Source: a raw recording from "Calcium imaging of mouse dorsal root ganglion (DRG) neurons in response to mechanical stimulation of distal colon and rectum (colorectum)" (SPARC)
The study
The authors record mouse dorsal root ganglion (DRG) neurons while stimulating the attached distal colon and rectum mechanically (distension, mucosal shear) and chemically, to characterize the colorectal sensory neurons and locate them across ganglia.

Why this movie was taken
It is one of many recordings made to find which neurons respond to each stimulus; nobody chose it for what it shows. It films an L6 ganglion of mouse 20201008 (saline group), live ex vivo and still connected to the colorectum. VGLUT2 sensory neurons express GCaMP6f (brighter when calcium rises); only a small share serve the colon. The file name indicates graded distension, steps from 15 to 60 mmHg; onset times are not recorded. "Lyr3" probably means a third focal layer. Left: widefield fluorescence, reduced in size. Right: same field, aligned, each spot's rise over baseline relative to its surroundings (black none, white 9%), lightly smoothed in space and time. It hides field-wide changes; focus shifts, movement or drifting debris can light it up, and rings or crescents during tissue shifts are probably dust. One frame in 7 of 1225 was kept (175), so brief events can be missed. No time stamps (complete recordings of this series last about 30 to 35 s); scale not recorded.

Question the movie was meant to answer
Do any neurons in this ganglion change their calcium signal during colorectal distension, and if so which, where and when?

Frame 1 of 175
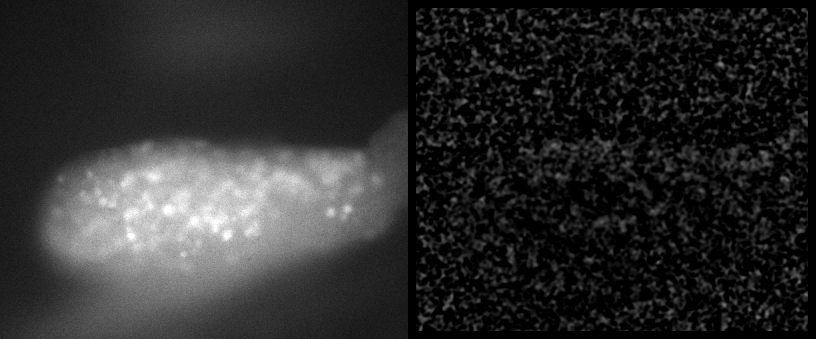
This L6 ganglion houses the cell bodies of sensory neurons whose peripheral axons reach the body, including the colorectum, and whose central axons enter the spinal cord. When distension stretches the gut wall, mechanically gated channels in the endings of colorectal afferents should depolarize them and start action potentials. Spikes that reach the soma open voltage-gated calcium channels there, and GCaMP6f brightens within a fraction of a second, then fades over roughly a second as calcium is cleared. DRG somata have few synapses on one another, so a responding cell should light up as an isolated spot. Graded pressure can separate low-threshold afferents from those recruited only at noxious levels, although only a few cells here are likely to serve the colon.

At the start the ganglion appears to be at rest. Dozens of somata stand out, clustered through its middle with a small group near one end, where the tissue narrows, probably toward a nerve or root. Their steady brightness may reflect indicator level, resting calcium or focal depth, so a bright cell is not necessarily a firing one. The rise map shows only fine speckle, slightly denser over the tissue but with no soma-sized spot, so no neuron has visibly raised its calcium above baseline.

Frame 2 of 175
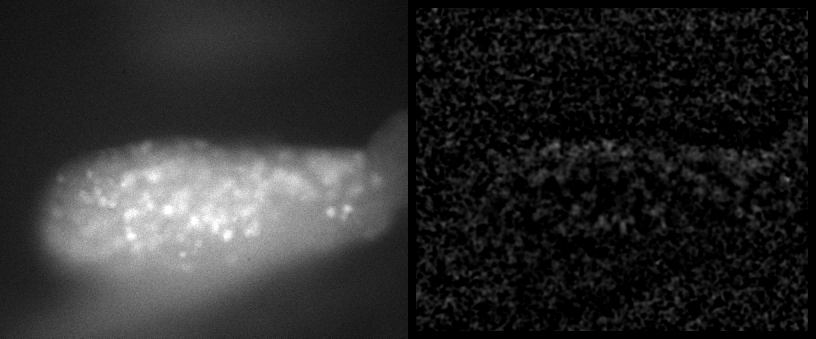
The ganglion stays at rest over this short interval, probably about 0.2 s: no soma visibly raises its calcium, and the same cells keep the same brightness. The rise map shows a faint, patchy band along the upper margin of the ganglion, slightly clearer than before as the speckle around it weakens. It has no soma-sized outline and barely exceeds the background flicker. Neurons driven by a shared gut stimulus would be expected to light up as separate round spots, so a diffuse band along an edge more likely reflects a slight shift of the tissue or uneven drift in baseline fluorescence than spiking.

This quiet says little about whether these neurons sense the colorectum. The distension may not have begun, or the pressure may still be below threshold for any colonic afferents in this focal layer.

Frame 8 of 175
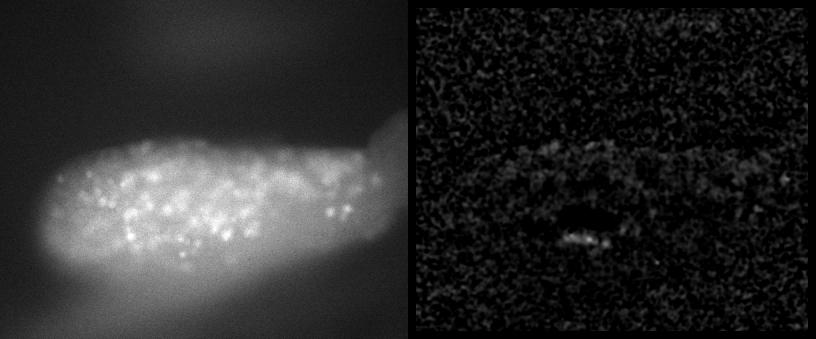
A small group of neurons at the lower edge of the main soma cluster may have raised their calcium, but a local movement of the tissue is likelier. For most of the interval the ganglion stayed at rest. Then, within about one kept frame (probably 0.2 s), three or four adjoining spots rose in the map, and two of them appear as brighter somata in the fluorescence view. That speed fits spikes opening calcium channels at the soma.

Two things argue against firing. Neighbouring somata share little synaptic drive, so such a tight row switching on together is unusual, and an oval just above it fell sharply below its surroundings, as when tissue slides or tilts. A separate recording of this ganglion at another focal depth shows a weaker version of the row at the same kept frame. That points to the stimulus protocol moving the tissue, so the first and lowest distension step may begin here and tug on the nerve. The movement itself is tiny, and the spots cannot be called distension-responsive.

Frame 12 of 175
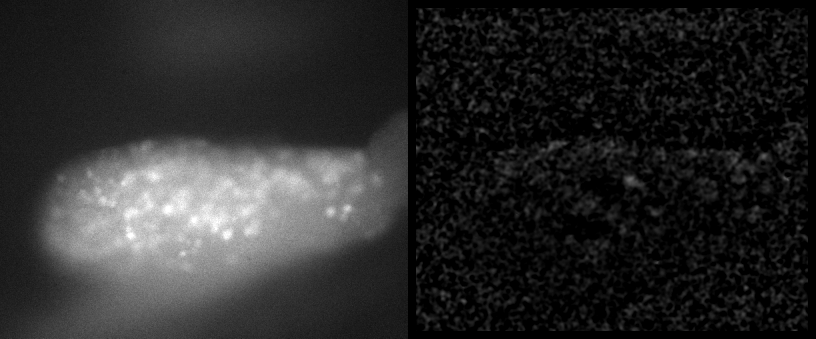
One neuron in the upper middle of the soma cluster may now be raising its calcium. A single, roughly soma-sized spot emerges there faintly, strengthens within about 0.2 to 0.4 s and then holds through this frame. An isolated spot that stays in place fits spikes arriving along one axon, with calcium entering faster than the cell clears it. The rise is small, though, and no soma clearly brightens at that place in the fluorescence view. A weak or slightly out-of-focus response is therefore possible, as is a slight change of focus. Its link to distension remains unknown.

The lower row of spots faded almost in place within roughly half a second. That timing suits GCaMP6f, but the dark oval above shrank and weakened over the same period, leaving only a trace. Neurons clearing calcium would not explain that paired recovery, so a brief local shift or passing debris is now the likelier cause. The other somata stay steady.

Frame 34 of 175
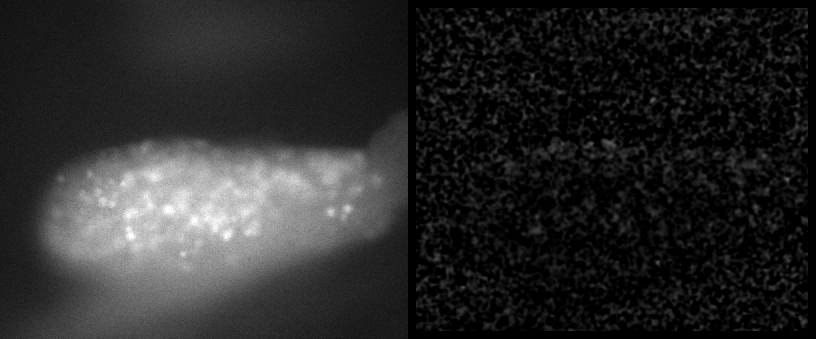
One neuron at the lower end of the soma cluster, on the side away from the narrow end, is the best candidate so far for a slow calcium rise. A spot over or beside a bright soma there climbs over roughly 1.5 s after the last note, holds its place for probably 4 s in all, and is dimmer and more diffuse now. One spike would give a shorter transient, so repeated low-rate firing could be keeping calcium up, as in a slowly adapting afferent under a held low pressure. The rise is only a few percent, however. Weaker spots just above it and further out along the same side share part of its time course, so a small held shift or tilt of the tissue could also explain it.

Two kept frames ago the tissue slipped back slightly, and for that one frame a faint arc appeared at the lower edge with the dark area below it rather than above. This is the earlier row and oval turned around, as expected if a tug that began with them is now being released, about 24 kept frames (probably 5 s) later.

The upper-middle candidate is gone within about four kept frames, too weak and brief to count as a response. The faint patches now along the upper margin follow the tissue edge, where movement is likelier than firing.

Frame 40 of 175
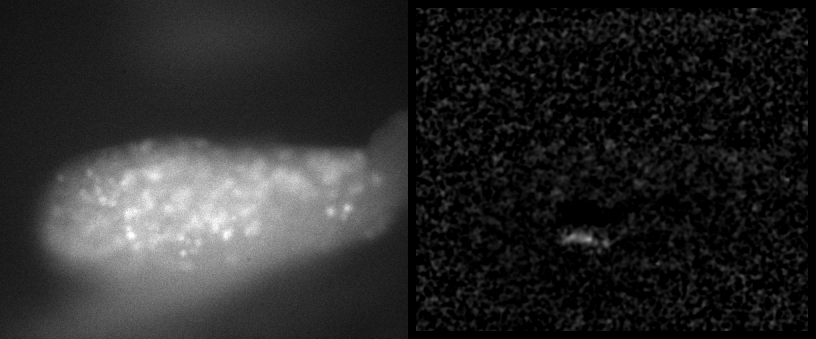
A second tug on the ganglion probably begins here, and it makes a row of neurons at the lower edge of the soma cluster look active again. A faint trace appears one kept frame ago and strengthens sharply in this one, and small somata at this edge stand out more clearly in the fluorescence view. The dark oval returns just above them in step with the row, and the tissue starts to move relative to the camera. This repeats the earlier pair at nearly the same place 32 kept frames later, probably 6 to 6.5 s.

If real, adjoining neurons would have fired almost together twice, while the region beside them lost signal. Separate recordings at two other focal depths show tissue movement within one or two kept frames of this moment. Movement locked to the protocol, most simply the next distension step pulling on the nerve, therefore explains both halves better than spikes, random debris or a spontaneous gut contraction. Pressure itself was not recorded.

The slow candidate at the far lower end has faded into the background within three or four kept frames. No other neuron clearly responds.

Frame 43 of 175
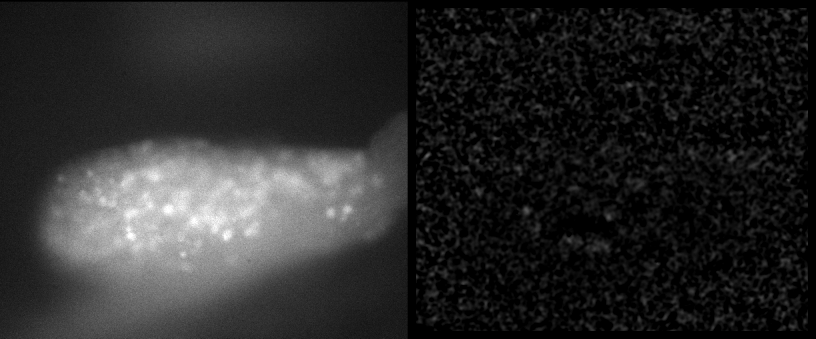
The lower row of neurons loses its apparent calcium rise within probably half a second, and the pattern again fits local tissue displacement better than firing. The row holds through the next kept frame, weakens clearly in the one after and is almost gone now. GCaMP6f could fade this fast after a short burst, but the dark oval above shrinks and recovers alongside it, as in the first episode. The tissue does not slip back as they fade: it has moved by a small fraction of a soma diameter and stays there. The row and oval therefore mark the moment of transition to a new position, as a pressure step that is then held would produce.

Two faint, compact spots appear only in this last frame, one to each side of the fading oval. Each could be a neuron starting to raise its calcium at the beginning of a stretch, but both are weak, and their timing during the shift makes a changed position or focus just as likely. A rise and fall while the tissue holds still would favour firing. No neuron can yet be tied to distension.

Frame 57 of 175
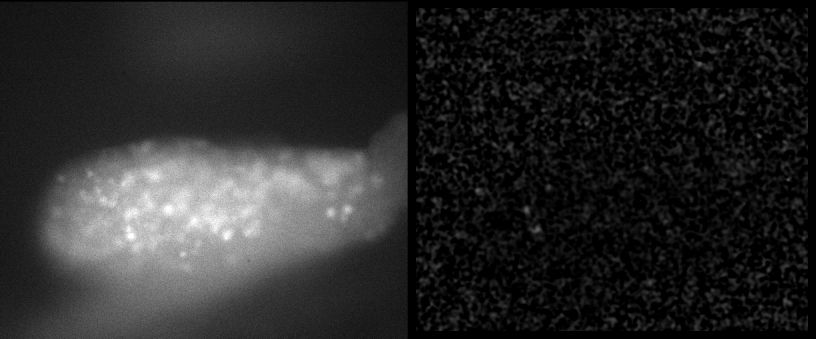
The two neurons flanking the oval diverge while the ganglion is held in its new position, and the short-lived one behaves more like a firing cell. The candidate toward the narrow end strengthens to a compact peak over probably 1 s, then fades within half a second or so. A short burst followed by calcium clearance could do this, and the tissue shows no matching movement. The neuron on the other side holds a weak rise throughout, joined by a spot just below it, near a pair of bright somata.

The persistent spots, with weaker ones further out, lie about where the slow candidate and its neighbours appeared before. Both times they follow a row-and-oval onset and then persist, so they go with the held displacement rather than with the onset itself. Low-threshold afferents firing steadily under held pressure would behave like this, and the spots climb over a second or two rather than jumping with the tissue. A slow creep or tilt that brings soma edges into focus could do the same, and several neighbouring spots sharing one time course makes that hard to dismiss. Most other neurons stay quiet.

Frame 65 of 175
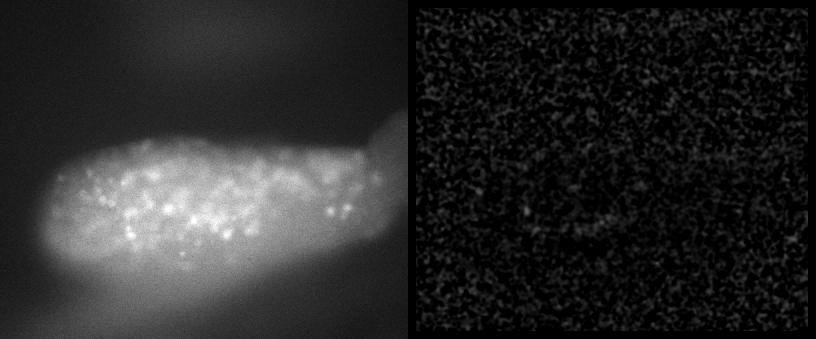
The ganglion abruptly slips back in this last frame, which probably marks the release of a held pressure step, and the sensory neurons show no clear response to it. Before that, over probably 1.5 s, two weak spots beside the bright somata stay in place, while a third, further out toward the ganglion's end, sharpens and then dims. If these are neurons, slow repetitive firing under held stretch could keep calcium slightly raised. All three places rose together in the earlier hold too, so a shared tilt or focus change remains possible.

As the tissue slips back, a faint arc appears along the lower edge of the cluster, slightly above the place where the row rose before, with the dark area now below it. This is the onset pattern reversed, as expected for movement in the opposite direction and not for a third volley of spikes. It comes about 24 to 25 kept frames after the tissue moved, close to the 5 s holds used for graded distension in this preparation [PMC6513768]. A gut contraction could also hold and release, but a timed step fits better.

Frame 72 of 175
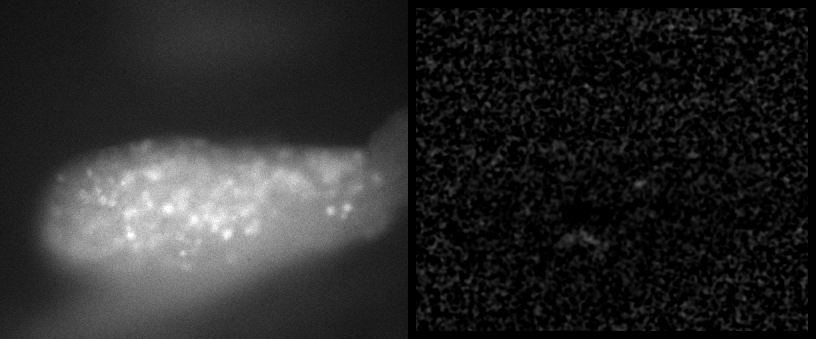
One neuron toward the narrow end is a weak candidate for firing. Its compact spot strengthens out of a faint background, is strongest around the middle of the interval and stays in place for probably 1 s or more. It lies several soma diameters from the earlier short-lived candidate, so it is a different place and probably a different cell. Continued low-rate spiking could hold calcium up there, and the spot persists as the lower row returns, so it is less tied to that disturbance. The rise is slight, however, and no soma clearly brightens.

The upper spot of the far-side pair holds briefly, then fades within about 1 s of the ganglion slipping back. Calcium clearing after a held stretch ended would look like this, as would tissue settling.

The row and the dark oval reappear together only in this last frame. The three onsets are evenly spaced, 32 kept frames apart or probably about 6.5 s, and the last two are separated by one hold of about 5 s and a short gap. That sequence favours a timed series of distension steps tugging on the nerve over gut rhythm, perfusion or coordinated firing. No neuron yet responds convincingly to a step.

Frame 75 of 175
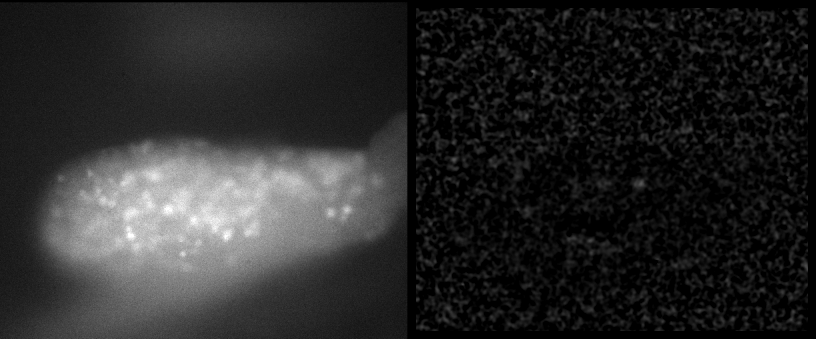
The lower row of neurons completes its third brief brightening, and the sequence again looks like tissue movement rather than shared firing. The row and the dark oval strengthen together one kept frame in, are still present in the next, and have nearly gone by the last, probably within 0.6 s. Spike-driven calcium would not explain why the oval deepens and recovers in step with the row. The ganglion meanwhile moves further than in the previous cycle and stays displaced, so the row marks the start of a hold and not a passing pulse. A higher distension step pulling harder on the nerve is the simplest cause, although pressure was not recorded.

The neuron toward the narrow end is little affected by this onset. Its spot stays in place throughout and is slightly rounder at the end, so the candidate rise began before the tug and has outlasted its start. Continued low-rate firing could hold its calcium up, but firing that precedes the step would not be caused by it, no soma clearly brightens there, and a small focus change could reshape so weak a signal. A faint spot on the far side of the oval appears with the row and weakens with it, so it probably belongs to the same movement. No response can yet be tied to distension.

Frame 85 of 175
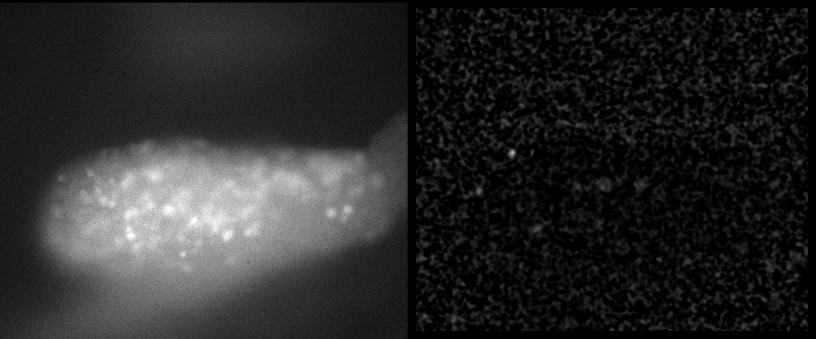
One neuron near the upper margin, toward the broad end of the ganglion, now shows a compact, isolated rise that is probably real firing. Its spot appears about two-thirds of the way through the interval, holds its place and strengthens to the last frame, over probably 0.6 s. One spike would peak faster, so calcium building up over repeated spikes fits better. Its local fluorescence rises by about 9%, well above its earlier fluctuation, although the cell is too dim and small to stand out by eye. The rise begins about 1.5 s after the ganglion was pulled to its new position, which is being held, so a tug at that moment does not produce it directly. An afferent recruited by the held stretch could fire with such a delay, and so could a spontaneously active cell. A fainter spot along the same margin vanished just before, too far away to be the same cell.

Further out at the broad end, another spot emerges early, stays put for probably 1.5 to 2 s and weakens at the end. It lies where earlier spots accompanied each hold, so steady low-rate firing and a held change of tilt both remain possible. The candidate toward the narrow end peaks mid-interval, then weakens, consistent with calcium clearing after firing or with refocusing.

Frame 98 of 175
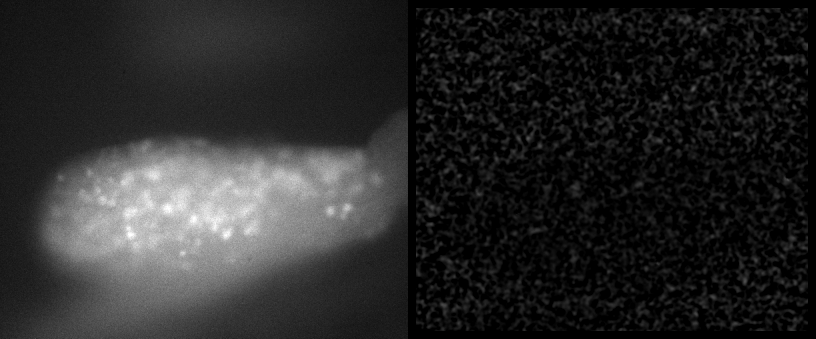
One neuron near the upper margin, toward the broad end, is now the best candidate for real firing. Its spot drops out soon after the last note, then returns sharply twice at the same place, with only a faint trace before the first return and between the two. The three peaks are probably about 1 s apart. Separate short bursts, with calcium cleared between them, would explain this better than the steady build-up I suggested earlier.

The ganglion keeps one displaced position while the spot flashes, so its rises and falls are not copies of the tissue movement. Local fluorescence climbs by about 8 to 12% at the two later peaks, several times its earlier fluctuation. Each flash seems to vanish within probably 0.4 s, however, which is quick for GCaMP6f in a soma, and a spot briefly lights up nearby while it is dark, so a small local shift at this edge is not fully excluded.

Over the last two kept frames the tissue slips back, about 24 kept frames after it was pulled, and the spot dies away almost together with it. A neuron recruited by a held pressure step would fall silent on release like this. One coincidence cannot exclude spontaneous bursting that happened to pause. The outer broad-end candidate and the one toward the narrow end fade.

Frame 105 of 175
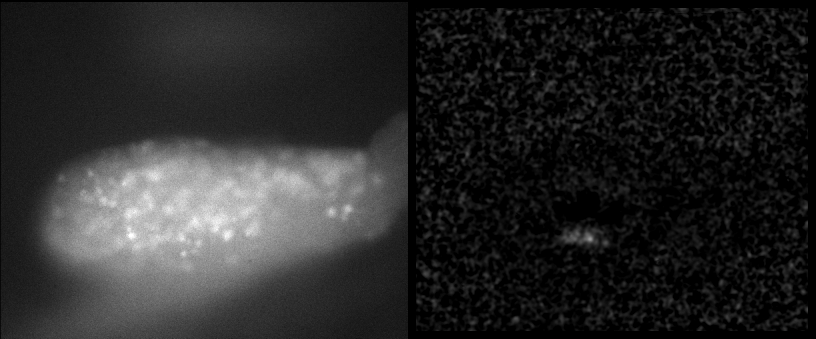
A fourth mechanical tug reaches the ganglion, and again the lower row of neurons appears to light up without good evidence of firing. The ganglion stays quiet and near its resting position for most of the interval. One kept frame ago the row and the dark oval appear faintly together, and both strengthen sharply in this one. Small somata at the lower edge look crisper, as expected if the tissue tilts or changes depth. The aligned view also gains a thin blank edge, a sign that the whole field moved.

The onsets are about 32 to 33 kept frames apart each time. The tissue does not simply pulse: after each of the previous two onsets it stayed displaced for about 24 to 25 kept frames, then slipped back for a gap of about 8. Holds of probably 5 s separated by short rests are what a timed series of pressure steps would give, and separately recorded focal layers of this ganglion move at this same kept frame. A perfusion pump or a free-running gut rhythm would not be expected to keep that phase from one recording to the next.

The upper-margin candidate stays dark through this gap, although its earlier peaks were only about 1 s apart. That silence between steps fits a distension-sensitive afferent and makes this neuron more interesting, but a pause in spontaneous firing would look the same.

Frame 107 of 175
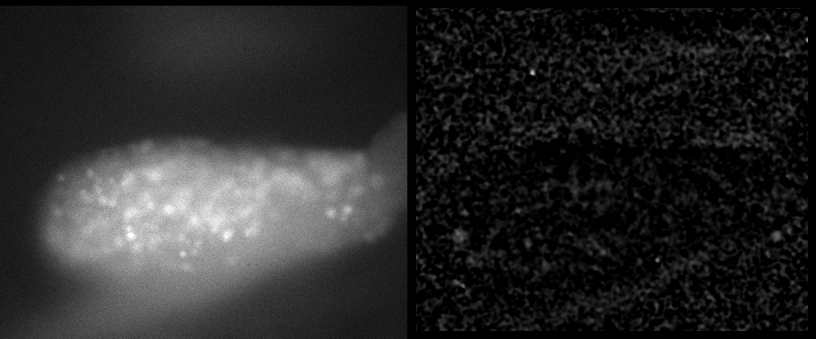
The whole ganglion has moved, more strongly than in any earlier tug, probably because the highest distension step now pulls on the nerve. Within probably 0.4 s it shifts by about half a soma diameter: the blank edge left by alignment widens, a faint bright band and a dark band form along the upper margin, and sharp points light up outside the somata, one of them off the tissue altogether. The points are dust fixed in the light path, over which alignment slides the image; recordings at other focal depths show them at the same places. Those recordings also shift at this same kept frame. An accidental bump is therefore very unlikely, and a timed stimulus is the simplest cause.

The lower row and the dark oval fade together as before, and several small somata there become less distinct. Two soma-sized spots appear near opposite ends of the ganglion, the broad-end one first. Afferents recruited by a stretch could do this, but both lie near tissue edges and arise during the shift, so movement is likelier. They would need a time course of their own, separate from the displacement, to count as candidates.

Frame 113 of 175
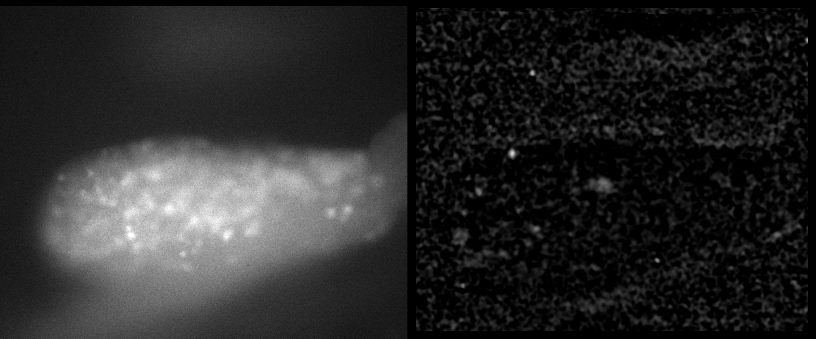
One neuron near the upper margin, toward the broad end, is probably firing again: a compact spot emerges there two kept frames ago and strengthens in each frame since, over probably 0.4 s. It lies where the earlier flashing candidate did, and its local fluorescence is up by about 7%, so calcium is entering that cell faster than it is cleared. The rise starts a little over 1 s after the tissue was pulled and while its position changes little, which favours firing over the shift itself. Being dark in the preceding rest and active during this hold fits an afferent recruited by strong stretch.

A broader patch in the upper middle of the cluster builds more gradually, then holds for probably half a second. It is about twice as wide as an in-focus soma, as expected of a neuron lying above or below this focal layer. Recordings at two other depths show a sharply focused neuron at the same tissue position whose calcium rises, so this is probably a second firing cell seen out of focus.

The ganglion has not moved back: the blank edge and the off-tissue points remain. A held displacement suits a pressure step. The broad-end spot persists with it and is therefore no useful test of firing, while its narrow-end counterpart thins to a streak.

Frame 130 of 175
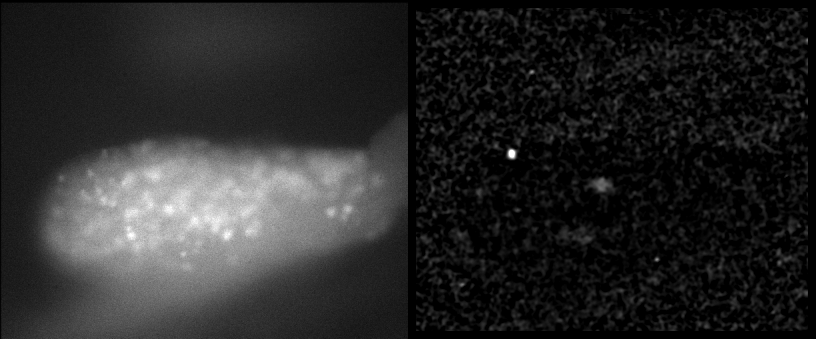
One neuron near the upper margin, toward the broad end, now gives the strongest evidence of firing so far. Its compact spot stays in place and strengthens over probably 3 s to become the brightest rise in the ganglion, with its local fluorescence up by about 15%. Repeated spikes bringing in calcium faster than it is cleared would explain this. A tiny soma is faintly discernible there. The build-up runs through almost the whole of the strongest displacement, as in a slowly adapting afferent under high held pressure.

In this last frame the ganglion abruptly shifts most of the way back, about 25 kept frames or 5 s after it was pulled, which probably marks release of the pressure. The dark bands and the off-tissue point fade, yet this spot does not, so dust or a displaced edge cannot be its cause. Calcium would need about a second to clear even if spiking stopped now, so its persistence does not yet show whether the cell follows pressure.

The upper-middle patch also outlasts the shift. It weakens midway while a spot beside it brightens, then recovers as that neighbour fades. Its width and its match to a neuron focused in other layers make an out-of-focus soma firing in two bouts the better reading; the neighbour is less certain.

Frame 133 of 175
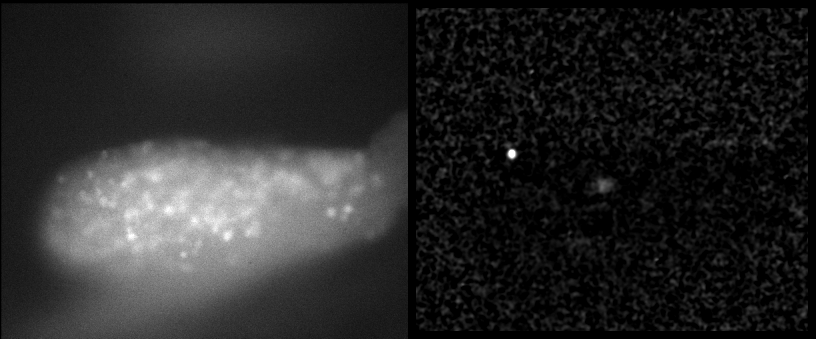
The neuron near the upper margin, toward the broad end, keeps its calcium high even though the ganglion has already shifted back. Its spot stays in place and grows slightly rounder and fuller over probably 0.6 s. The map is at its ceiling there, so whether calcium is still climbing or has levelled off cannot be read from it. If the shift marks release of pressure, the cell either keeps firing beyond the stimulus or fires independently of it; slow clearance alone could cover so short a time.

The row peaks one kept frame in and has nearly gone by the last, weaker than before. It comes about 26 kept frames after its previous return, not 32 to 33, because it accompanies the end of the long displacement rather than the start of another. The separately recorded layers move back at the same kept frame, so this is the protocol and not an irregular gut contraction.

The upper-middle patch is brightest as the row peaks, but it keeps its broad, round shape, has no dark partner, and is still clear when the row has nearly gone. It was also bright before the row appeared. An out-of-focus neuron whose calcium is starting to clear explains this better than movement, although the shift may add to its peak.

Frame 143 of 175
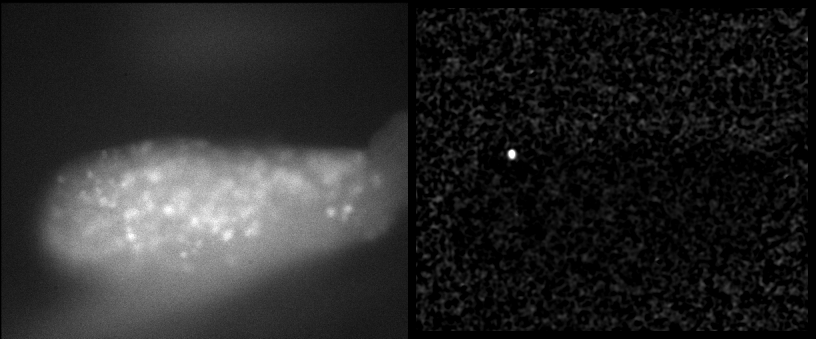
The neuron near the upper margin probably paused or slowed its firing, then fired faster again. Its spot shrinks and dims over about the first 0.5 s, is weakest a third of the way through, and is back at the map's ceiling within about 0.5 s, where it stays in place. Its local fluorescence falls to about half its earlier rise, then climbs to roughly 20% above rest, the highest so far. Fewer spikes would let the soma clear calcium, and renewed spiking would refill it. Both phases take several kept frames, which suits GCaMP6f better than the abrupt flashes seen here earlier.

The ganglion has stayed still since it shifted back, so neither the dip nor the rebound is a movement of the tissue. The rebound begins more than 1 s after the presumed release of pressure and is too large to be leftover calcium. The cell must be firing without the strongest stretch, as an after-discharge or spontaneously.

The upper-middle patch fades smoothly over about 1.5 s and does not return. That gradual loss suits an out-of-focus neuron clearing calcium after its firing ended, separately from the upper-margin cell. No third neuron joins in.

